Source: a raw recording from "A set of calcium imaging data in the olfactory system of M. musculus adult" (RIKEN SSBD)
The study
In vivo two-photon GCaMP imaging of sensory neurons, their axon terminals in glomeruli, and mitral/tufted cells, comparing activity during nasal airflow (natural breathing, artificial sniffing or continuous flow) and during odors at several dilutions.

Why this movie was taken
One odor trial of many, scanned as a narrow strip at about 28 Hz to follow single sniff cycles. A living, tracheotomized mouse receives artificial sniffing (inferred, one cycle per 0.6 s) and acetophenone 1:100 (inferred from the label) for 12 s. Onset is not recorded; about 55 s is inferred from other sampled trials, so the end would be near 67 s. GCaMP3 is in mitral/tufted cells (dendrites in glomeruli, inferred). Both panels show the same 509 x 24 µm strip. Top: fluorescence (gray). Bottom: dF/F against the 48-53 s mean, blurred 4 µm: black no change, red to yellow to white increase, blue to cyan decrease. 264 frames, 0.106 s apart, each the mean of 3 scans, cover 48.0-75.9 s of an 81 s recording. No motion or bleaching correction.

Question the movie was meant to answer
Does mitral/tufted calcium signal change around odor exposure or with the sniff cycle and, if so, where, when and in which direction?

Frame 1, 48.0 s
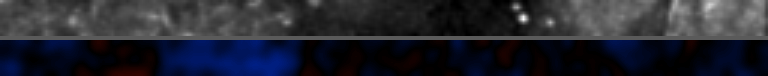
Mitral and tufted cells, the olfactory bulb's output neurons, each send a primary dendrite into one glomerulus, where axons of sensory neurons sharing one odorant receptor release glutamate. Periglomerular and short-axon cells shape that drive through inhibition. Spikes and synaptic input let calcium into the dendritic tuft, and GCaMP3 reports it with a lag of tenths of a second, so a 0.6 s sniff cycle should appear smoothed. From other work, sensory neurons respond to airflow pressure as well as odorants, so sniffing alone can pace some glomeruli. Acetophenone will test whether odor adds to, reshapes or suppresses that activity.

The odor is probably still about 7 s away, so this is the sniff-driven state. Textured GCaMP3-bearing neuropil, probably glomerular tufts, flanks a dim stretch with little labelled dendrite; the few bright dots there may be small processes or cell bodies. One patch about 90 µm wide, the size of a glomerulus, sits uniformly below its own 48–53 s average, while the rest stays near baseline with weak, noise-like mottling. The tufts in that patch are probably at a low point of an ongoing fluctuation, perhaps sniff-locked; a single frame cannot show inhibition or rhythm, and slight tissue motion remains possible.

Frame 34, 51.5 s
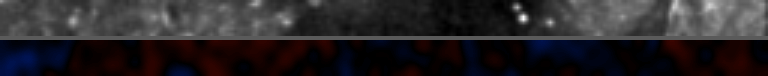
The tufts are following the sniff before any odor arrives. In the roughly 90 µm patch and in the territory at the strip's far end, GCaMP3 signal rises and falls six times between 48.0 and 51.5 s, once per 0.6 s, by about 11% from trough to peak. The earlier low in the patch was therefore one trough of a running cycle, not a lasting suppression. The tufts between these two territories ripple by about 5%, the neuropil across the dim stretch by under 3%, and the adjoining half of the dim stretch by under 2%.

Receptor neurons and bulb output neurons also lock to sniffing without odor in other mice (PMC7378796), so glutamate released on each inhalation is the likely cause, and its unequal strength fits glomeruli whose receptors differ in airflow sensitivity. Sideways tissue movement at the sniff period stays under 0.1 µm, so pulsation is a poor explanation, although axial movement is not excluded.

The patch's peaks shrink around 50.1–50.8 s, then reach 13% above its mean at 51.3 s, while those at the far end stay more even. Neighbouring glomeruli therefore share the sniff's timing but are also modulated separately, perhaps by local inhibition.

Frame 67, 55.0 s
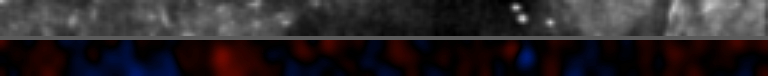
The mitral/tufted tufts are still paced by the sniff, with no sustained odor response yet. In the end territory, GCaMP3 signal peaks about every 0.6 s from 51.9 to 54.9 s, again by roughly 11% from trough to peak. The roughly 90 µm patch bordering the dim stretch keeps the same timing while its level wanders: its troughs reach about 12% below the mean at 52.2 and 53.4 s, and its peaks recover to 8% above it at 54.3 s. The tufts between them ripple more weakly and drift a few per cent below their mean, while the dim stretch and the neuropil beyond it change little. This mismatch argues against a strip-wide brightness change.

Inhalation-driven receptor input probably sets the rhythm, and periglomerular inhibition or slow changes in drive could set how strongly each glomerulus follows. The rhythm precedes the inferred odor onset and matches that of the previous seconds, so airflow rather than acetophenone is its likely source. The brightest dot shows a paired gain and loss at 55.0 s, more like slight movement than calcium change.

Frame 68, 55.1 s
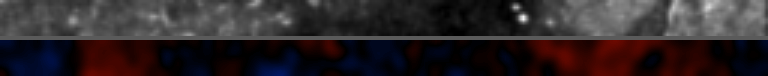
Tufts on the far side of the dim stretch, fairly steady until now, rise together: GCaMP3 signal reaches about 8% above its mean across most of the first territory there, and lesser rises extend into the next one, over about 115 µm in all. Across the dim stretch, the tufts that had been partly low also move about 7% above their mean over about 50 µm, while the small focus beside them fades and the far-end tufts go low. The changes are therefore patchy rather than strip-wide.

Only 0.1 s has passed, about a sixth of a sniff, and the far-end low falls where the airflow rhythm puts its trough, so the rise elsewhere is not simply that rhythm. The territory beyond the dim stretch had not exceeded about 3% before, which makes noise unlikely there, whereas the 50 µm group had reached this level earlier. A new burst of receptor-axon glutamate on this inhalation could produce both. It falls near the inferred odor onset, but only persistence or growth over later sniffs would show that acetophenone drives it.

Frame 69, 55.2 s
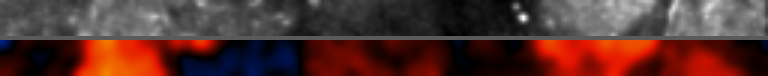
Mitral and tufted tufts in separate territories are now strongly recruited. Across about 60 µm on one side of the dim stretch, and about 85 µm on the other, GCaMP3 signal climbs well beyond any earlier fluctuation sampled here, and raw fluorescence brightens too. The outermost territory beyond the second group rises less. Because the rise grew within 0.1 s in the same places that had begun to rise at 55.1 s, that earlier change now looks like the start of a response rather than noise.

Such fast, shared timing fits a volley of receptor-axon glutamate set by one inhalation, probably the first to carry acetophenone, although an unusually strong airflow response is possible. The roughly 90 µm patch between the activated tufts and the dim stretch stays mostly slightly below its mean, so recruitment is selective. Those tufts may lack matching receptor input or receive lateral inhibition, but their dip is within baseline range. The dim stretch rises weakly, perhaps from sparse processes or out-of-focus neuropil.

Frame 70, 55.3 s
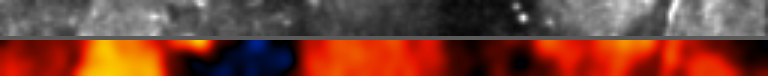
The odor bulb response is spreading to a territory that lagged. In the half of the dim stretch beside the patch still below its mean, GCaMP3 signal goes from weakly raised to strongly raised across about 90 µm in 0.1 s, and raw fluorescence brightens. Its glomerulus-like width and sharp border suggest a weakly labelled glomerulus, so my earlier reading of sparse or out-of-focus processes now looks less likely. Low resting fluorescence may exaggerate its fractional rise.

The first-recruited 60 µm of tufts climb further, whereas those across the dim stretch gain little, and the far-end tufts rise moderately. These staggered rises probably reflect differences in receptor sensitivity and in local excitation and inhibition, within what may be one inhalation. The patch between the two steeply rising territories stays low over about 60 µm, so scattered light or a strip-wide shift explains this poorly. Those tufts could lack matching receptor input or be inhibited, but the dip remains modest.

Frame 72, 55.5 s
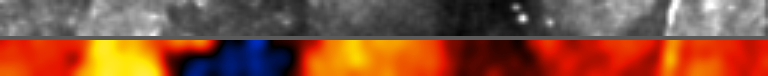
The response is now dividing into early and late territories, about 0.4 s after the first rise and so still within one sniff's length. Tufts in the weakly labelled glomerulus climb from about 36% to 54% above their mean in the first 0.1 s, most steeply near the middle, then level off. The first-recruited 60 µm climbs steadily, from about 64% to 82%. Across the remaining dim stretch, the early-responding tufts have levelled off and slip from 32% to 27%. Beyond them, the outermost tufts nearest the strip's edge stay within about 10% of their mean until 55.4 s, then reach nearly 30% by 55.5 s, while the inner part of that territory was already rising; the tufts at the opposite end also climb.

Later recruitment probably reflects lower receptor sensitivity or slower excitation among tufted and mitral cells, while feedback inhibition could already limit the early group. The abrupt gain lies at the strip's edge, where slight movement could contribute. The quiet patch stays below its mean, perhaps slightly more broadly. Persisting while its neighbours strengthen, this favours inhibition somewhat, but the dip remains within baseline range.

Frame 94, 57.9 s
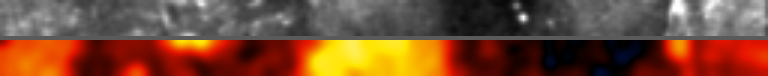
The territories now part ways: some mitral and tufted tufts respond briefly, others for several sniffs. Tufts across the dim stretch fall to about 12% above their mean by 56.2 s and are almost back to it by 57.4 s. The first-recruited 60 µm peaks near 93% at 55.9 s, halves by 56.8 s and is still about 17% up at 57.9 s. The weakly labelled glomerulus instead keeps peaking at 77–80%. This persistence makes acetophenone more likely than one strong airflow response; the fading elsewhere probably reflects feedback inhibition or adaptation of receptor drive.

The sustained glomerulus peaks at 56.1, 56.7, 57.3 and 57.9 s and sinks to about 50% between peaks, so sniff-paced glutamate release rides on sustained excitation. The end territory follows it closely; the outermost tufts peak roughly 0.15 s later, perhaps through slower receptor input.

The quiet patch is being recruited slowly: its own sniff ripple persists, with troughs rising from 8% below the mean at 55.7 s to about the mean by 57.5 s, and peaks climbing to 19%. Fading inhibition from the first-recruited tufts, or receptor input that builds over sniffs, could explain this. A thin process also becomes visible at its border, so a focus shift may contribute.

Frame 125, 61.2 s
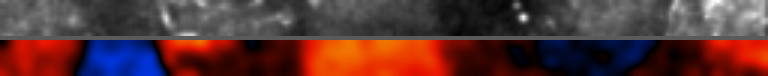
The first-recruited tufts have passed from excitation to suppression while acetophenone is probably still present. Their 60 µm territory crosses its mean near 58.7 s and sinks to about 15% below it by 60.6 s, then stays low; raw fluorescence dims too. Its edges match the territory that rose first, and raised tufts flank it, so bleaching or a strip-wide shift fits poorly, though a local focus change could contribute. Recurrent inhibition could outlast the early burst, or adapting receptor axons could withdraw the airflow drive that set its baseline. In other mice, suppressed mitral/tufted calcium nearly always came with reduced glutamate input (PMC8059884), which leans toward lost drive.

The early-responding tufts across the dim stretch undershoot by only a few per cent. Averaged over each sniff, the weakly labelled glomerulus eases from about 65% to 55% above its mean, suggesting partial adaptation, and the far-end tufts weaken slightly.

The formerly quiet patch rises as its neighbour sinks: its sniff average roughly doubles to about 26%, and its peaks grow from 19% to 37–39%. Relief from inhibition is therefore possible, as is receptor input that facilitates over sniffs. It, the weakly labelled glomerulus and the end territory ripple together every 0.6 s, whereas the suppressed tufts ripple by only about 4%.

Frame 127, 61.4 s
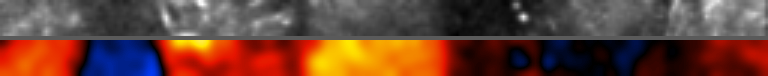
Several mitral/tufted territories are being re-excited within a single sniff cycle, while suppression persists in the first-recruited 60 µm. Over 0.2 s, about a third of a sniff, GCaMP3 signal climbs steadily in the weakly labelled glomerulus, in the formerly quiet patch and in the end territory beyond the suppressed tufts. The rise falls where the continuing 0.6 s rhythm puts an upswing, so a fresh volley of receptor-axon glutamate from one inhalation is the likely cause.

The suppressed tufts barely recover, so that inhalation either brings them little excitation or inhibition cancels it. The early-responding tufts across the dim stretch lose only some of their weak undershoot, and the outermost tufts beyond them fall slightly, as expected if they follow the sniff a little later, so this is not strip-wide brightening.

The formerly quiet patch rises from about 15–20% to 30% above its mean across most of its width, within the swing it has shown on recent sniffs. Its processes also look sharp, so a focus shift may add a little to its rise.

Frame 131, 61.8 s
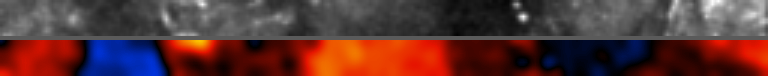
The tufts re-excited in the last interval now lose that calcium together, completing a rise and fall in about 0.6 s, one sniff. GCaMP3 signal in the weakly labelled glomerulus, the formerly quiet patch and the end territory peaks around 61.5 s, eases by 61.6 s, then drops faster through 61.8 s. Receptor-axon glutamate release probably wanes after inhalation while calcium is cleared. This cycle matches those before it in period and size.

The weakly labelled glomerulus swings from about 65% to 40% above its mean, so the sniff wave rides on a sustained odor response, whereas the formerly quiet patch falls by more than half, from about 34% to 13%. Its processes stay similarly sharp, so focus shift explains little of this fall; one small raised focus persists at its edge.

The suppressed tufts sink by only about 3%, so little of this volley reaches them, or inhibition cancels it. The outermost tufts peak about 0.1 s after the others, at 61.6 s, and have fallen again by 61.8 s, perhaps because their input arrives later, although slight movement could contribute there.

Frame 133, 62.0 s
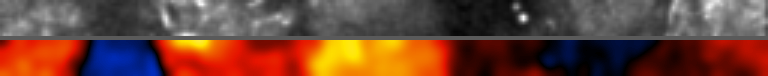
Mitral and tufted tufts are being excited again in the same three territories, about one sniff after their last rise began. From the trough at 61.8 s, GCaMP3 signal climbs through 62.0 s in the weakly labelled glomerulus, the formerly quiet patch and the end territory. The repeat at 0.6 s continues the rhythm seen since odor began, as sniff-paced glutamate release from receptor axons would. The rise spreads across nearly the whole formerly quiet patch, whose processes keep their shape, so focus shift is a weaker explanation.

The outermost tufts decline slightly while the others rise, as they did during the previous upswing. They follow the sniff about a quarter of a cycle later, roughly 0.15 s, perhaps through slower receptor input, feedforward inhibition or a different mix of mitral and tufted dendrites; movement at the strip's edge is not excluded.

The first-recruited tufts stay suppressed with little recovery, so their suppression spans both volleys, and the early-responding tufts across the dim stretch keep their weak undershoot.

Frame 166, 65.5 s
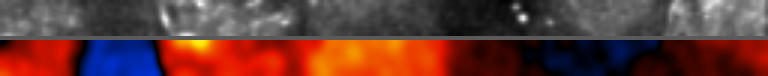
The mitral/tufted network is holding a divided, near-steady odor response, paced by the sniff, while acetophenone is probably still flowing. From 62.0 to 65.5 s the weakly labelled glomerulus, the formerly quiet patch and the end territory rise and fall together six times, once per 0.6 s, by about 20–25% from trough to peak. The first-recruited tufts remain suppressed within unchanged borders and ripple by under 3%, and the early-responding tufts keep their weak undershoot. Continued receptor-axon glutamate on each inhalation probably sustains the first group. Lasting inhibition or lost airflow drive could hold the second down.

The sustained territories change in opposite directions beneath this rhythm. In the weakly labelled glomerulus the peaks ease from about 64% to 60% above the mean, and the end territory also declines slightly, which fits slow adaptation of receptor input. The formerly quiet patch instead strengthens, its peaks growing from about 34% to 43–45%, so its drive is still building, perhaps as inhibition relaxes or as input facilitates over repeated sniffs, a range of glutamate dynamics known from other mice (PMC8059884). The outermost tufts keep peaking roughly 0.15 s after the others.

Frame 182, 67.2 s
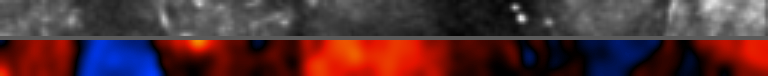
Mitral and tufted tufts are following the sniff cycle, on top of an odor response that has not clearly ended. In the weakly labelled glomerulus, the formerly quiet patch and the end territory, GCaMP3 signal peaks around 65.7, 66.3 and 66.9 s and is low around 66.0 and 66.5 s, then falls again to 67.2 s. These moments fall where a 0.6 s rhythm extended from the 61.5 s peak puts them, so sniff-paced glutamate release continues.

The formerly quiet patch swings between about 40% and 14% above its mean, so most of its drive is phasic; the weakly labelled glomerulus moves between about 57% and 38%, perhaps because its input or calcium outlasts each inhalation. The outermost tufts peak at 65.8, 66.4 and 67.1 s, again about 0.15 s late, so their delay is consistent rather than an opposite phase.

The first-recruited tufts stay suppressed with little ripple. The latest trough is deepest, but with odor expected to end near 67 s, one trough cannot show declining input.

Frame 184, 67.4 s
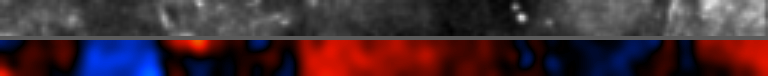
Mitral and tufted tufts appear to be missing their next sniff-paced excitation, the first sign that acetophenone drive may be ending. From the 0.6 s rhythm, GCaMP3 signal should now be climbing toward a peak near 67.5 s. Instead it keeps falling in the weakly labelled glomerulus, the formerly quiet patch and the end territory, mostly in the first 0.1 s and more slowly afterwards. The 67.2 s low I called a trough was therefore not the bottom.

With odor expected to end near 67 s, receptor axons probably release less glutamate on this inhalation, leaving calcium to decay. A late or weak sniff could look the same. The weakly labelled glomerulus remains clearly raised, while the formerly quiet patch reaches about its mean, with small areas below it.

The first-recruited tufts stay suppressed, so their inhibition, or lost airflow drive, has not begun to lift. The outermost tufts dip, then partly recover, so the decline is not strip-wide.

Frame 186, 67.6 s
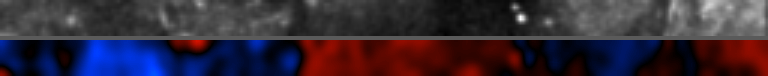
Mitral and tufted tufts have now passed the expected 67.5 s sniff peak without an upswing, so acetophenone drive has probably fallen sharply. In the weakly labelled glomerulus, GCaMP3 signal keeps falling through 67.6 s, most clearly in its strongly excited part, yet stays above its mean. With less receptor-axon glutamate, calcium clearance and the indicator's slow decay could account for this gradual loss; a skipped or delayed sniff remains possible.

The formerly quiet patch and the end territory go from near their means to mostly below them. Inhibition outlasting excitation could cause this, but both territories had similarly modest lows before odor. The small raised focus persists at the patch's edge.

The outermost tufts now weaken too, but the early-responding tufts keep nearly the same weak undershoot, so dimming is still not uniform. The first-recruited tufts remain suppressed within the same borders, with no rebound, so whatever holds them down outlasts the waning excitation so far.

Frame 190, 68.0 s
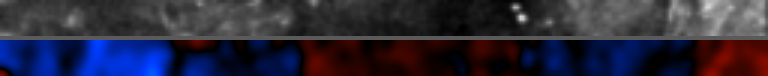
Mitral and tufted tufts are still losing excitation, and a second sniff-paced upswing seems not to be arriving. On the 0.6 s rhythm, GCaMP3 signal should be climbing well before 68.1 s, but the weakly labelled glomerulus declines smoothly from about 13% to 5% above its mean, roughly halving every 0.3 s as calcium is cleared and the indicator relaxes. Two missed upswings make a single skipped or delayed sniff less likely than acetophenone leaving the nose. The end territory and the formerly quiet patch also lack the airflow ripple they had before odor, so either their airflow drive is temporarily weakened, perhaps by adapted receptor axons or lingering inhibition, or sniffing has paused.

The end territory sinks to about 11% below its mean by 68.0 s, below its earlier airflow troughs, so it is passing from excitation into an undershoot; movement at the strip's edge remains possible.

The formerly quiet patch stays mostly just below its mean without sinking further, and the small focus at its edge fades late. The first-recruited tufts remain suppressed without rebound. The outermost tufts stay raised, so the decline remains territory-specific.

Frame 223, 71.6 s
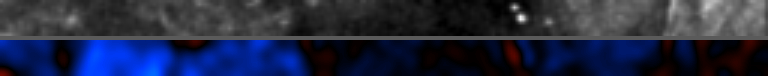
Mitral and tufted tufts lose their remaining excitation, while suppression outlasts the odor. GCaMP3 signal in the weakly labelled glomerulus reaches its mean by about 69 s, then wavers at or slightly below it; the outermost tufts also lose their rise by 69 s. The airflow rhythm stays weak: until about 71 s the end territory ripples by only about 2%, against 11% before odor, and lies 11–14% below its mean. Adapted receptor axons or prolonged inhibition could blunt its response to air, although weaker sniffs would look similar. It starts to lift from about 71 s.

The first-recruited tufts stay about 21% below their mean with no recovery, slightly deeper than during odor, probably more than 4 s after it ended. The early-responding tufts across the dim stretch also deepen, to about 7% below their mean. Bleaching may add to the mild lows, but not to these borders.

The formerly quiet patch stays mildly low apart from a brief return to its mean near 69.4 s, then dips about 12% at 71.5 s, so ongoing fluctuation is a likelier cause than a new off-response. The small focus at its edge, which I said had faded, is back; the tissue has slid about 1 µm sideways since about 65 s, which probably contributes.

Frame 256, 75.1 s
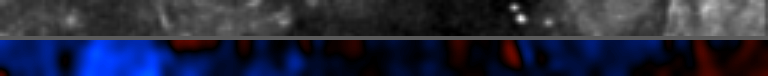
The bulb's airflow rhythm is returning after odor, while suppression persists locally. In the end territory, GCaMP3 signal again rises and falls every 0.6 s, by about 6% from trough to peak, at the same phase as before odor, and its average lifts to about 7% below its mean. Artificial sniffing therefore continues, and the preceding near-silence probably reflected receptor axons recovering from adaptation, or fading inhibition, rather than stopped airflow.

In the first-recruited territory, signal stays about 21% low within the same borders to 75.1 s, probably 8 s after acetophenone ended, without the small ripple it had before odor. That outlasts a single inhibitory volley, so lost airflow drive, prolonged inhibition or slow intrinsic currents are likelier; a local focus change remains possible. The early-responding tufts across the dim stretch keep a mild undershoot that eases from about 7% to 5%.

The formerly quiet patch swings between about its mean and 10–13% below it, with a weak sniff ripple riding on slower fluctuation, as before odor, rather than a lasting off-response. The weakly labelled glomerulus shows only noise-like mottling around its mean. The outermost tufts rise to about 10% near 73.8 s and then subside, which could be activity or slight movement.

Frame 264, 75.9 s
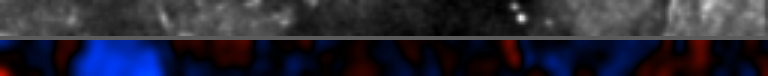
The bulb's output tufts stay in their post-odor state, with the first-recruited territory still suppressed within the same borders, probably about 9 s after acetophenone ended. These close moments span more than one 0.6 s sniff, yet GCaMP3 signal there varies by only about 1%. Whatever holds those tufts down is steady, fitting lost airflow drive or prolonged inhibition better than inhibition renewed by each sniff, although a lasting focus change is not excluded.

The end territory and the formerly quiet patch do follow the sniff. The end territory goes from about 9% below its mean at 75.1 s to 4% below at 75.3 s, back to 10% below at 75.6 s, and reaches its mean at 75.9 s. The patch moves with it, slightly raised at 75.4 s, lower at 75.7 s and at its mean by 75.9 s. Airflow-driven glutamate release is therefore pacing them again, though more weakly than before odor.

The weakly labelled glomerulus, which rippled strongly during odor, only mottles around its mean while sniffing continues. Its rhythm was therefore carried mainly by odor-evoked glutamate, unlike that of the end territory and the patch.

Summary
Each mitral or tufted cell reads one glomerulus, where receptor-axon glutamate excites it and local interneurons restrain it. Before odor (48.0–55.0 s) the end territory and the later quiet patch already rose and fell with each 0.6 s sniff, by about 11%; other territories did so less. From 55.1 s GCaMP3 signal rose steeply on both sides of the dim stretch, and by 55.3 s in a weakly labelled glomerulus within it, while the quiet patch stayed low. The territories then diverged. Early-responding tufts across the dim stretch were near their mean by about 57 s and later undershot weakly. The first-recruited 60 µm peaked near 93%, crossed its mean near 58.7 s and became suppressed. The weakly labelled glomerulus stayed raised for about 12 s, with slow adaptation, while the quiet patch was recruited over several sniffs from about 57 s. Throughout odor these two and the end territory rippled every 0.6 s, probably with inhalation-driven glutamate; the outermost tufts followed about 0.15 s later. Upswings failed after 66.9 s, and excitation was gone by about 69 s. The airflow ripple was almost absent until about 71 s, then partly returned. The first-recruited tufts were still 21% low at 75.9 s.

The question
Answered for this trial: yes to both. Mitral/tufted signal changes around the inferred odor period in both directions and by territory: selective increases from 55.1 s, a sustained increase in the weakly labelled glomerulus until about 67 s, a delayed increase in the quiet patch, and suppression of the first-recruited territory from about 58.7 s to the end. Sniff-cycle modulation is present before odor in some territories, grows to about 20–25% during odor, is blunted just after it and partly recovers. Three other trials of this odor show the same main pattern, and in each the response begins at a similar sniff phase. Odor timing is inferred, sniffing was not recorded, and a sideways drift of about 1 µm occurs from about 65 s.

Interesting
1. The first-recruited tufts switch from excitation to suppression that lasts about 9 s beyond the probable odor end and lose their airflow ripple. The switch recurs in three other trials that start without this dimming, so bleaching or a chance focus change is unlikely. Lost receptor drive is a leading explanation, since suppressed mitral/tufted calcium usually accompanies reduced glutamate in other mice (PMC8059884), but prolonged inhibition is not excluded. Glutamate and calcium imaging together, with local GABA-receptor block, would separate these.

2. Airflow and odor pace different glomeruli. The weakly labelled glomerulus barely follows air (under 2%) yet ripples by more than 20% in odor, whereas the end territory and quiet patch follow both, and their airflow ripple is weaker for several seconds after odor. Receptor adaptation or lingering inhibition could blunt it. I am fairly sure of the pattern, which recurs, but not its cause. Imaging receptor axons while varying odor duration would test it.

3. The quiet patch dips slightly while its neighbours surge, then is recruited over 2–3 s. The delay recurs in three other trials; the dip also recurs but is close to baseline variation. Early lateral inhibition or facilitating input could explain this. Glutamate imaging, and silencing short-axon or periglomerular cells, would help.

